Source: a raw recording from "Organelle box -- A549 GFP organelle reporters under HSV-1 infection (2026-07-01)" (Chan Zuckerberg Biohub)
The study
Live A549 human lung adenocarcinoma cells, each well carrying one GFP-tagged organelle marker, are left uninfected or infected with mCherry-tagged herpes simplex virus 1 (HSV-1) at MOI 3 and imaged on a spinning-disk confocal.

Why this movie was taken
It is one of 16 infected fields with this marker; 9 uninfected fields (well A3) are the control. Nobody chose it for what it shows, and fields of one well may overlap. Top left: GFP-tagged SLC3A2, a plasma membrane marker, as a maximum projection that may not span the cells' whole depth. Top right: label-free phase, reconstructed from brightfield, one plane. Bottom left: the virus's mCherry, which fills infected cells, one plane. Bottom right: Hoechst (DNA), one plane. There are 7 frames, at 0, 3, 6, 9, 12, 15 and 18 h after virus was added; 0.351 µm per pixel. Cells can move, divide or detach unseen between frames. Fluorescence is reduced in size and shown at gamma 0.7 with fixed contrast, and the brightest parts can saturate. Bleaching, drift and focus are not corrected.

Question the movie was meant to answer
What, if anything, changes in the plasma membrane marker, cell shape, nuclei and viral mCherry signal over 18 h after virus is added, and when?

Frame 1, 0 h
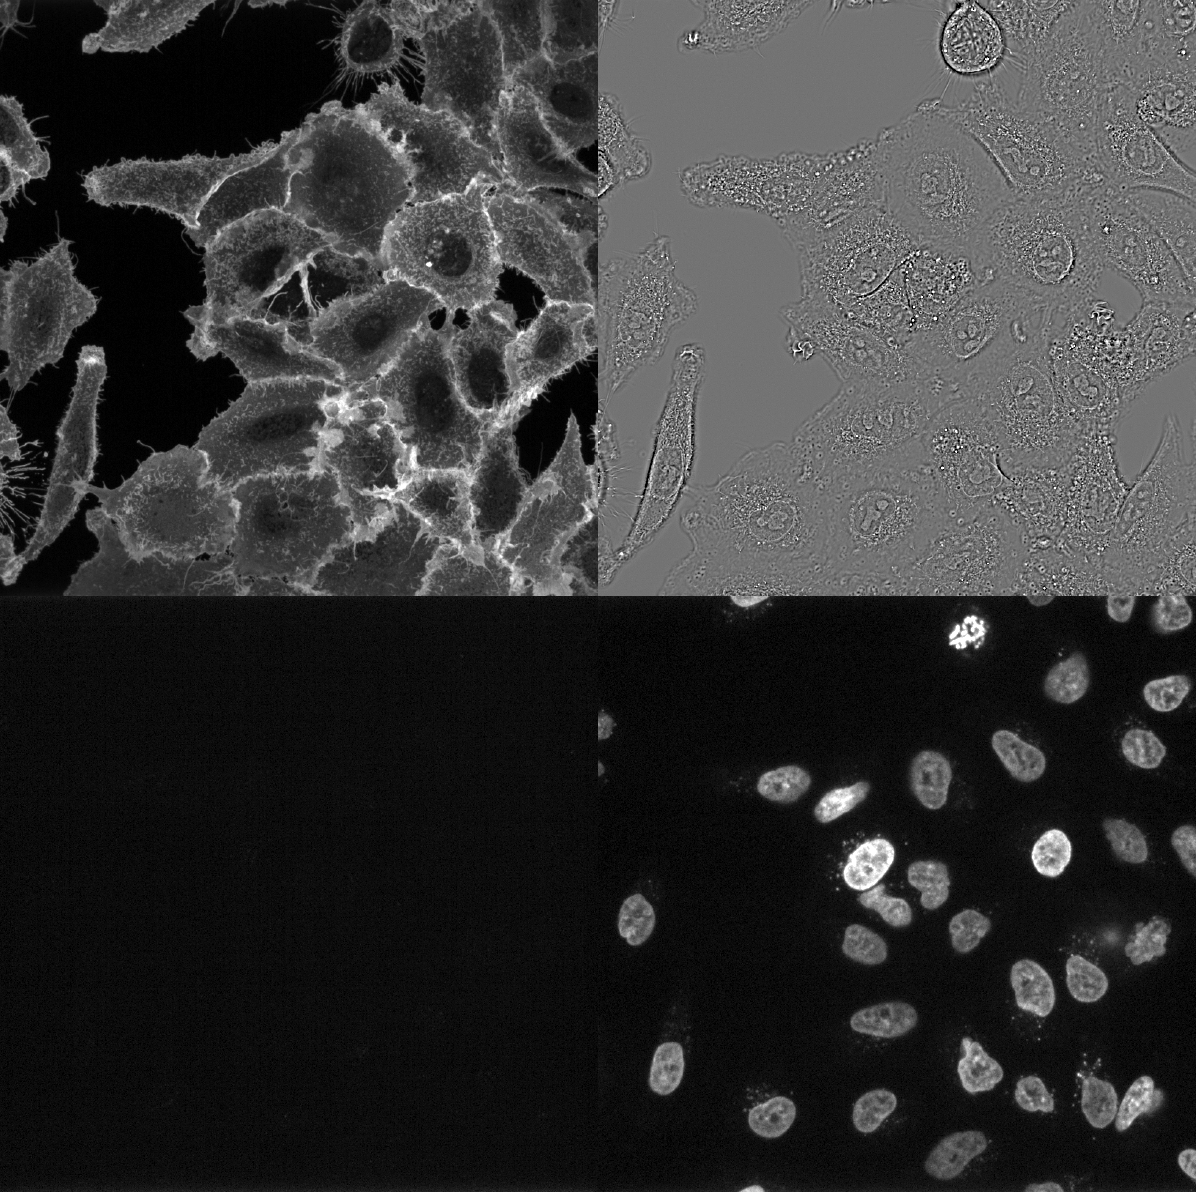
These are A549 lung carcinoma cells just given HSV-1, and they still look like a healthy, proliferating epithelial culture. They spread in a loose island with open substrate around it. SLC3A2 (CD98 heavy chain) is a surface glycoprotein known to partner amino acid transporters such as LAT1 and to bind β-integrins. Here it coats whole cells and is strongest at cell-cell borders, where membranes overlap or fold, and along fine microvillus-like protrusions and filopodia; the nuclear regions are dimmer.

Most interphase nuclei are smooth ovals with textured chromatin, and phase shows nucleoli inside them, though a few nuclei are lobed. One cell at the island's upper edge has rounded up for mitosis: its chromosomes are condensed and thin membrane fibres, probably retraction fibres, radiate from it. Hoechst specks beside some nuclei are probably dye in cytoplasmic organelles.

In other work, HSV-1 fuses with the cell, sends its capsid along microtubules to the nucleus, and there expresses and replicates its genome, reorganising chromatin, cytoskeleton and membrane traffic. No cell shows mCherry above background, as expected before viral expression, so this frame cannot reveal which cells have taken up virus. It is the baseline for asking when reporter expression, nuclear remodelling, rounding and SLC3A2 redistribution follow.

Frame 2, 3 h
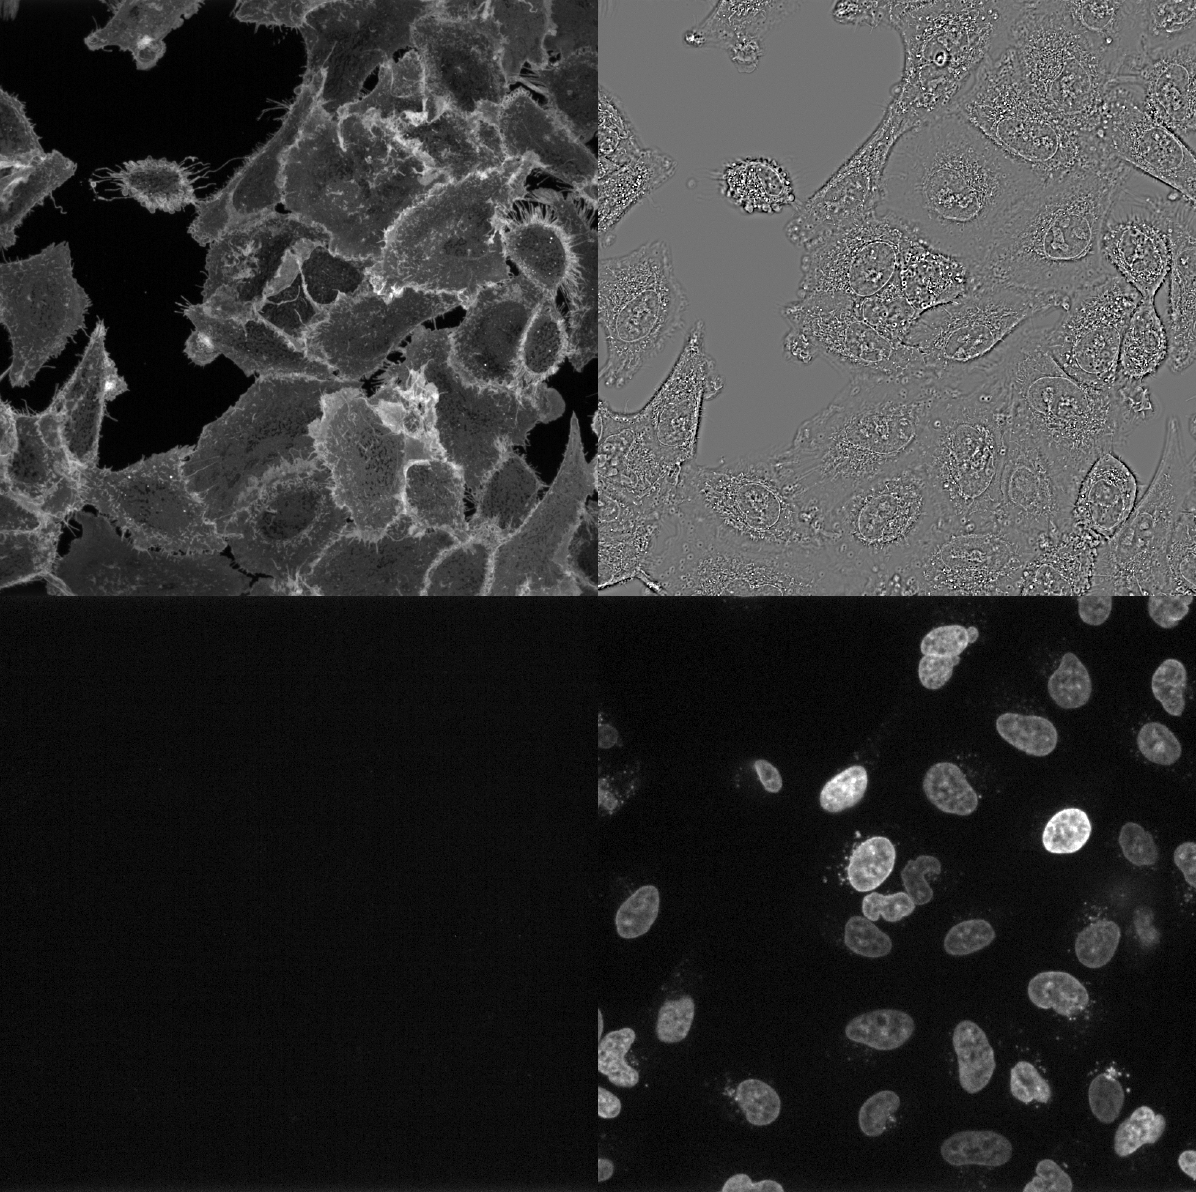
The culture is still behaving mostly like motile epithelial cells, and no viral reporter is detectable at 3 h. That does not rule out infection: in other work, HSV-1 immediate-early genes are active by now, but mCherry must accumulate and mature before it shows.

The clearest change is in attachment. The long cell on the island's open side has pulled away from its neighbours into a compact, granular body with trailing membrane fibres and a smaller nucleus in this plane. Two neighbours on the island's far side have also narrowed, with fringes of SLC3A2-coated fibres. Actomyosin contraction with adhesions left behind would produce this; early viral effect, migration and stress all fit. Other cells remain spread or have moved into new contacts, and SLC3A2 still marks surfaces and borders.

The mitotic cell is gone. A spread cell nearby has a lobed or double nucleus with a small bud, possibly the product of faulty division, though its lineage was not seen. Other nuclei keep textured chromatin, without clear viral-type remodelling.

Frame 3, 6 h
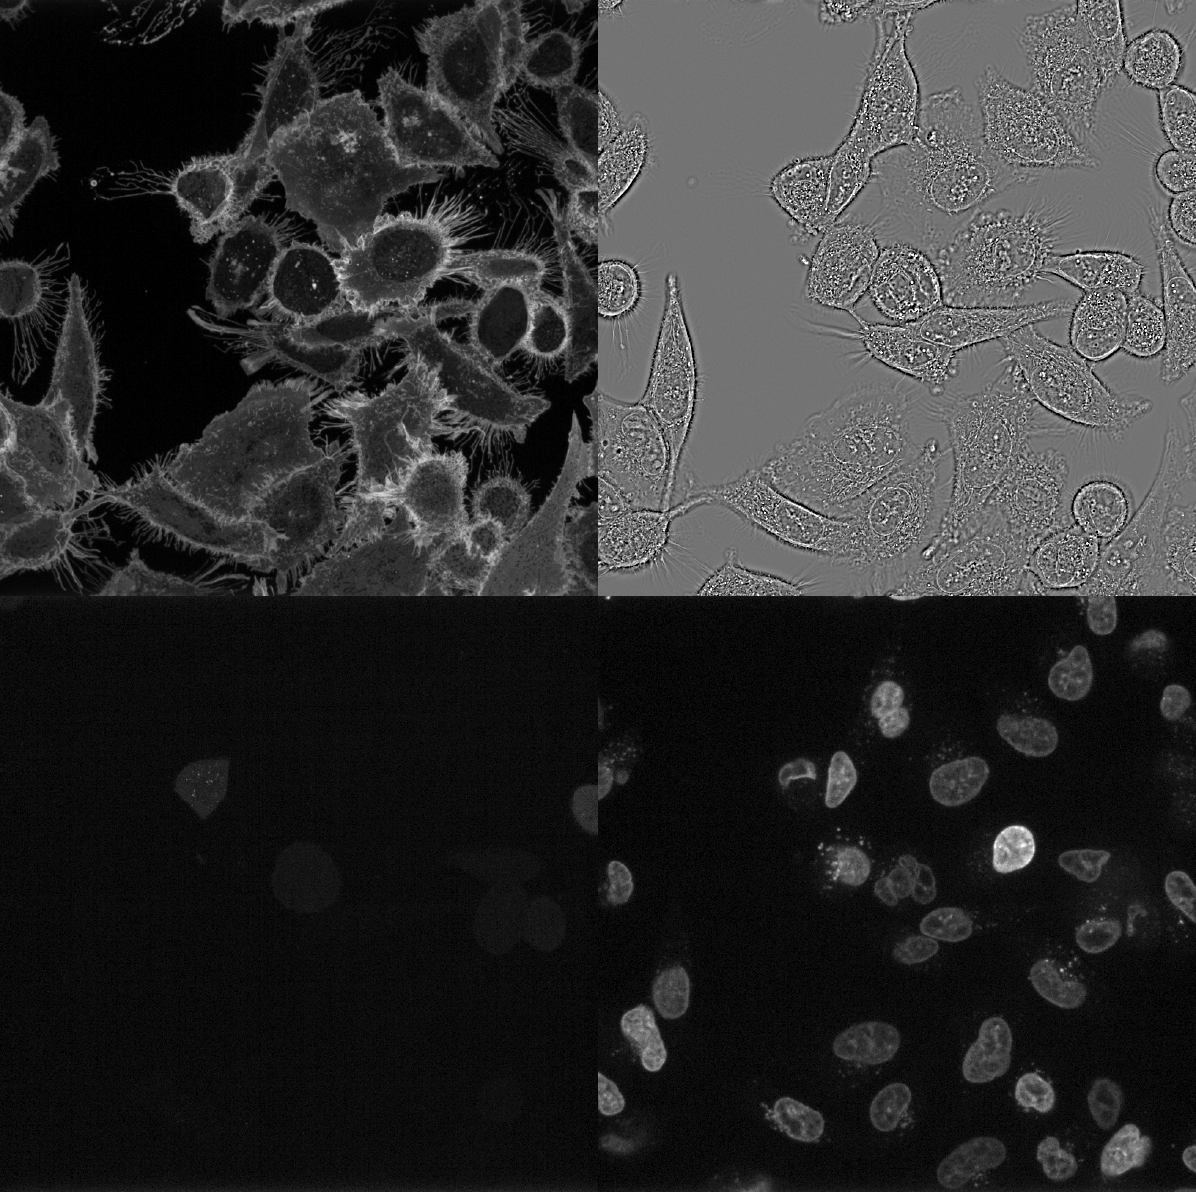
Infection is now visible, and much of the island is losing its spread, cohesive form. mCherry rises above background over about 5 of 34 nuclei: most strongly in a cell cut by the field's far border, about half as strongly in one at the open edge, which also has small puncta of unclear identity, and faintly in a few narrowed or rounded far-side cells and one in the centre. In other work, reporter onset within one HSV-1 infection varies by more than 3 h between cells (PMC5671993), so staggering is expected.

The open-edge cell is probably the compact body from 3 h, now against the island with its old fibres still on the substrate. Several contracting cells show no clear mCherry. Uninfected fields stay spread and fill their gaps over the same hours, so infection ahead of the reporter now fits better than stress alone.

SLC3A2 dims by about a quarter within cells since 3 h, even in cells that remain flat, while uninfected fields hold steady, so bleaching is not the cause. Viral shutoff of host protein supply is a likely one. The rest still coats surfaces and retraction fibres, with small spots over some cell bodies that could be vesicles or folds.

The open-edge cell's DNA forms a crescent, and other positive cells have dim, hollow or lobed nuclei. Viral replication compartments can push chromatin aside, but nuclear deformation also fits.

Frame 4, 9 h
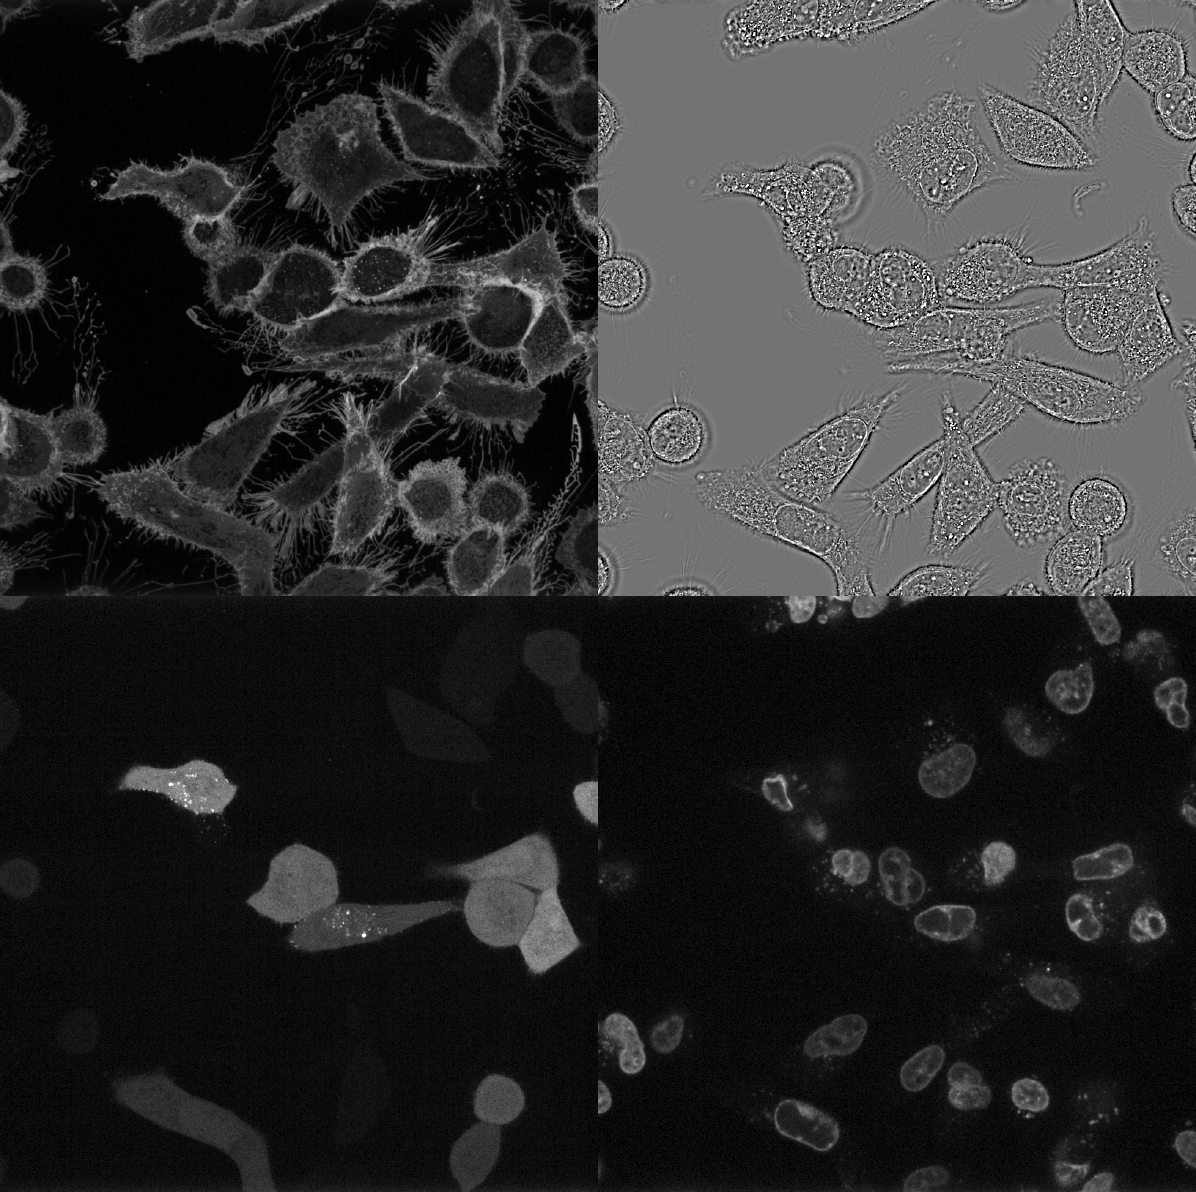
Viral gene expression has risen steeply and spread through the culture: mCherry now covers about two-thirds of the nuclei in the plane. It is roughly 8 to 20 times brighter in the tracked cells that were positive at 6 h and newly clear in a long cell by the island's open side, several rounded cells and, faintly, narrowed cells at the upper edge. Staggered entry or dose still explains this better than cell-to-cell spread, which would probably need more time. Puncta enlarge in the open-edge cell and appear in a spindle cell; their identity remains unclear.

Several mCherry-positive nuclei now have a DNA rim around dark interiors, sometimes crossed by chromatin strands. This strengthens the case for viral replication compartments displacing host chromatin. The large, still-spread cell without mCherry keeps an ordinary oval nucleus.

Cells in the lower island have contracted into spindles or rounded, opening gaps and leaving SLC3A2-coated fibres. In other work, viral shutoff lowers integrin-adhesion and matrix gene products by 8 h (PMC7925104), which could loosen grip. Rounding is not one-way, however: two strongly positive far-side cells have re-spread, so adhesion still works there.

SLC3A2 within cells has fallen to about 60% of its 3 h level, including in the large flat cell that lacks mCherry. On fibres left near the upper edge it now outlines round swellings a few micrometres or less across, resembling migrasomes. It still marks surfaces and contacts, with no clear internalisation.

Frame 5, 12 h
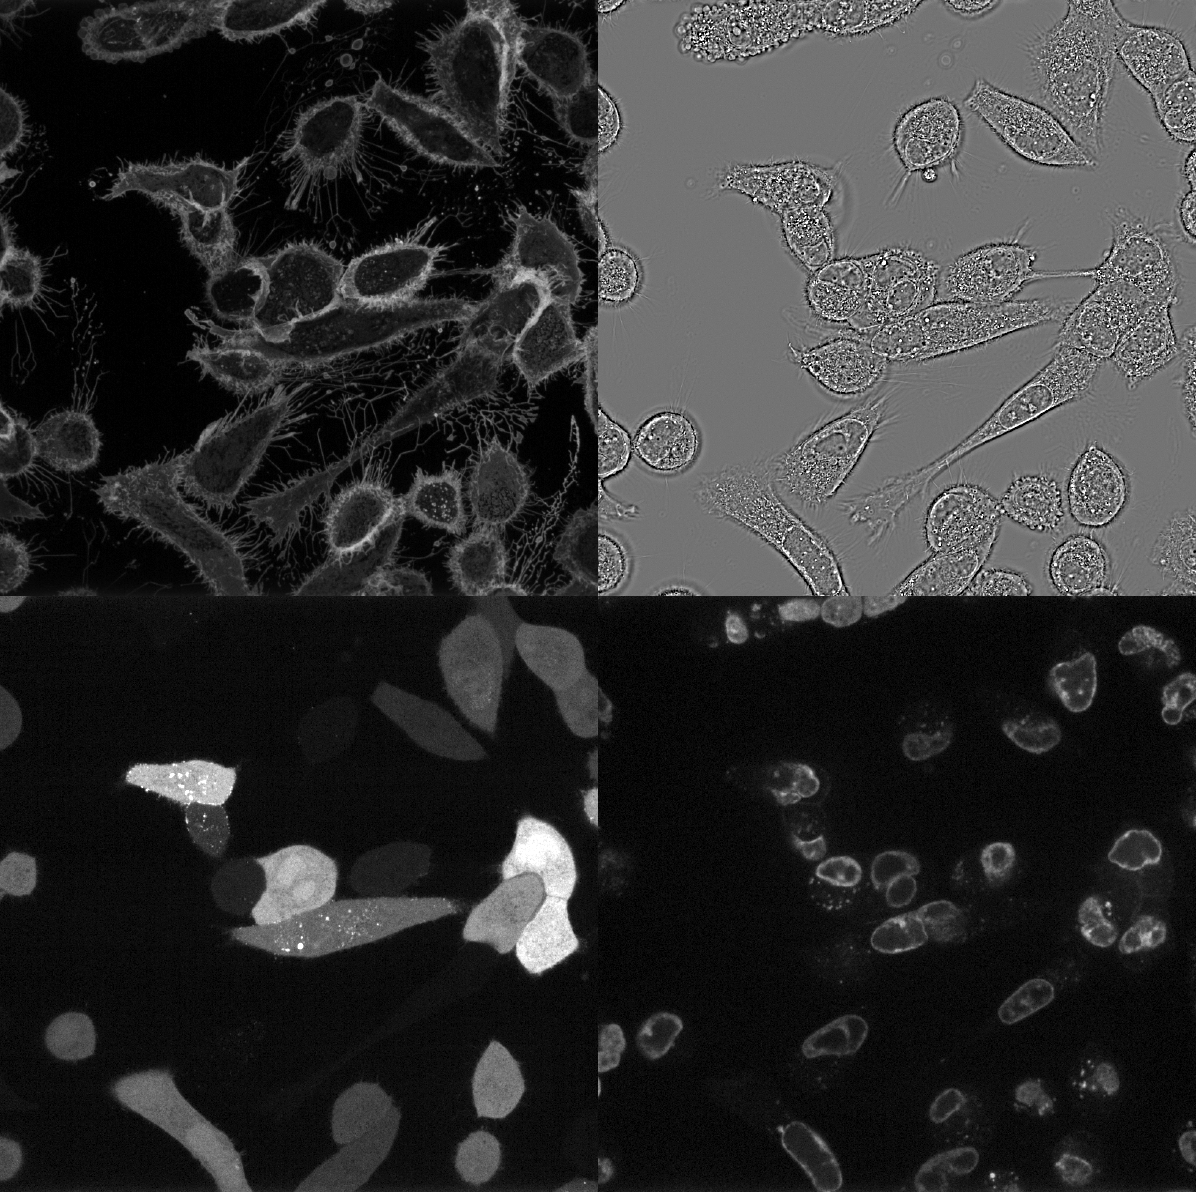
Infection now reaches about four in five nuclei in the plane, up from two-thirds, and it moves as a gradient of stages rather than a synchronous wave. The far-side cells have become the brightest, upper-edge cells have clearly strengthened, and faint mCherry appears in cells beside the central and open-edge positives. Those neighbours could be late first-round infections or early local spread; the frames cannot separate these.

The large spread cell that lacked mCherry at 9 h has collapsed into a compact body trailing retraction fibres, with only a trace of mCherry and a smaller nucleus. This supports contraction beginning around or before detectable reporter. Yet a lower cell has stretched into a long, thin form with a fan-like end and barely any mCherry, so motility persists.

In the central cell, mCherry is enriched over its hollow nuclear lobes, probably through nuclear retention. DNA rims are widespread, even in a lower cell with at most faint mCherry puncta. Uninfected nuclei stay textured at this age, so that rim probably precedes the reporter.

SLC3A2 remains at surfaces and contacts, and its dimming has slowed. One small mCherry-negative cell is covered in surface knobs and shows bright SLC3A2 spots, either vesicles or projected blebs. Two of the round swellings on the upper fibres now hold a trace of mCherry, so they contain cytoplasm from an infected cell.

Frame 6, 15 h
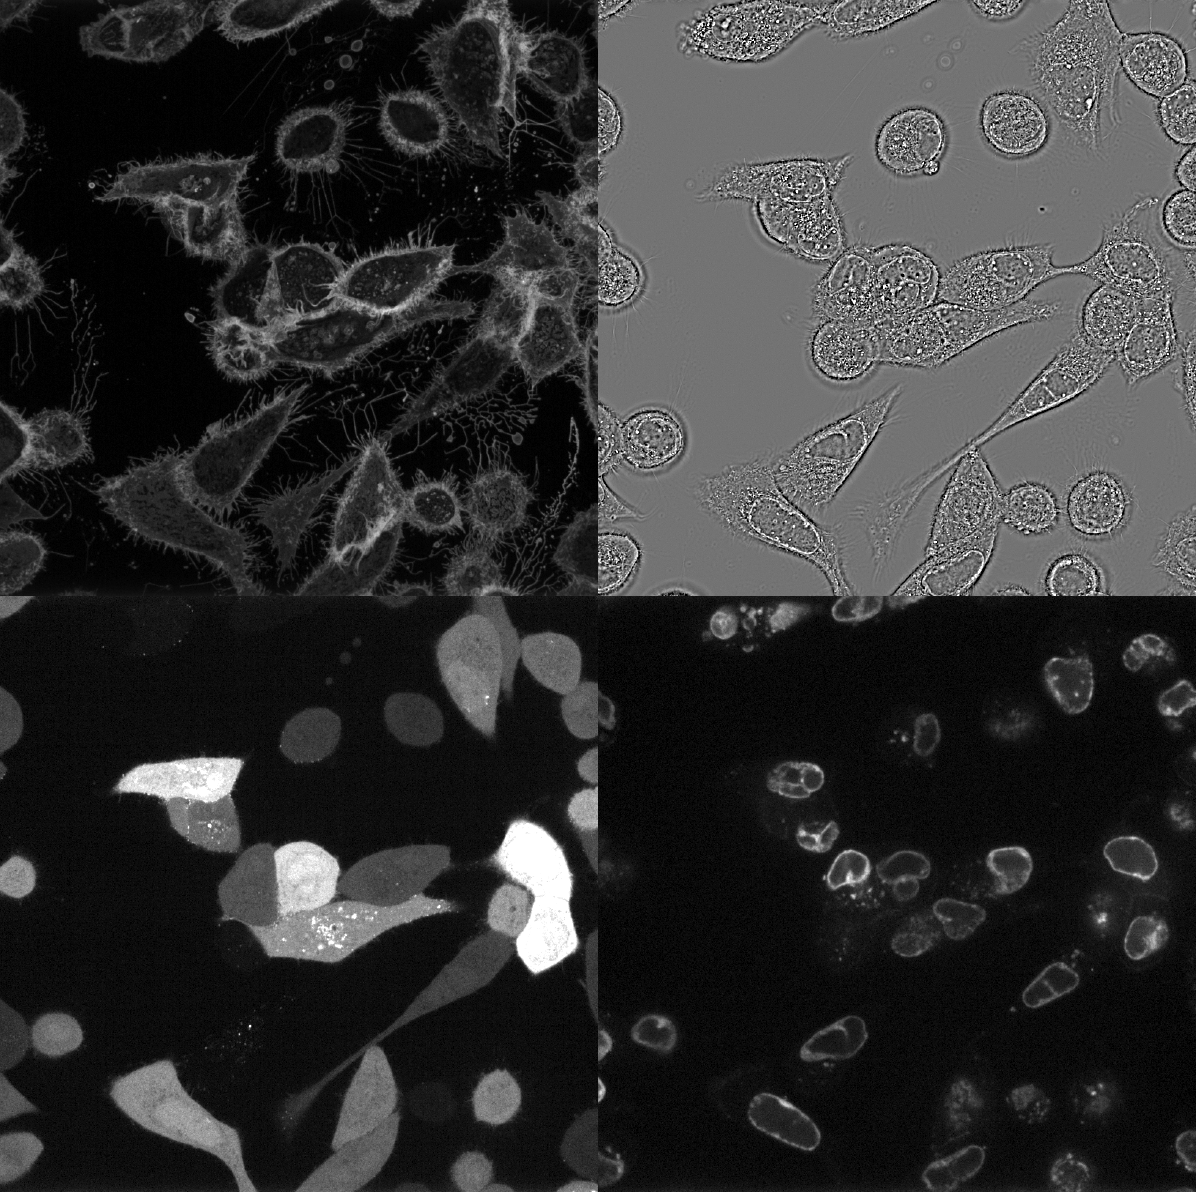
Late-starting infections are now catching up, and nearly every nucleus in the plane lies in mCherry-positive cytoplasm. The cells flanking the central positive, the compact upper cell that collapsed by 12 h and the long thin cell all gain mCherry several-fold, while the far-side pair saturates the display, so further accumulation there cannot be judged. The long thin cell is informative: its nucleus already had a DNA rim at 12 h with barely any mCherry. This supports nuclear remodelling beginning before the reporter is readily detectable. However, a lower spread cell keeps a rimmed nucleus with only scattered mCherry puncta, so the delay is variable or reporter expression there is poor.

An upper spindle and a cell below the central cluster have rounded, probably through contraction and weakened adhesion. The spindle's mCherry hardly changes, so its reporter has nearly stalled; the other cell has almost none. The spindle's nucleus blurs, probably partly because rounding lifts it from focus. A positive lower cell has instead elongated, so cytoskeletal remodelling remains reversible.

SLC3A2 still marks surfaces and contacts. The small knobbly cell now shows its first faint mCherry, with fewer knobs and dimmer SLC3A2 spots, so blebbing preceded its reporter. Ring-like SLC3A2 patches over the open-edge and spindle cells do not coincide with the mCherry puncta and could be internal membrane or surface folds. The swellings on the upper fibres brighten, and a third gains mCherry, so at least some may still be connected to a cell.

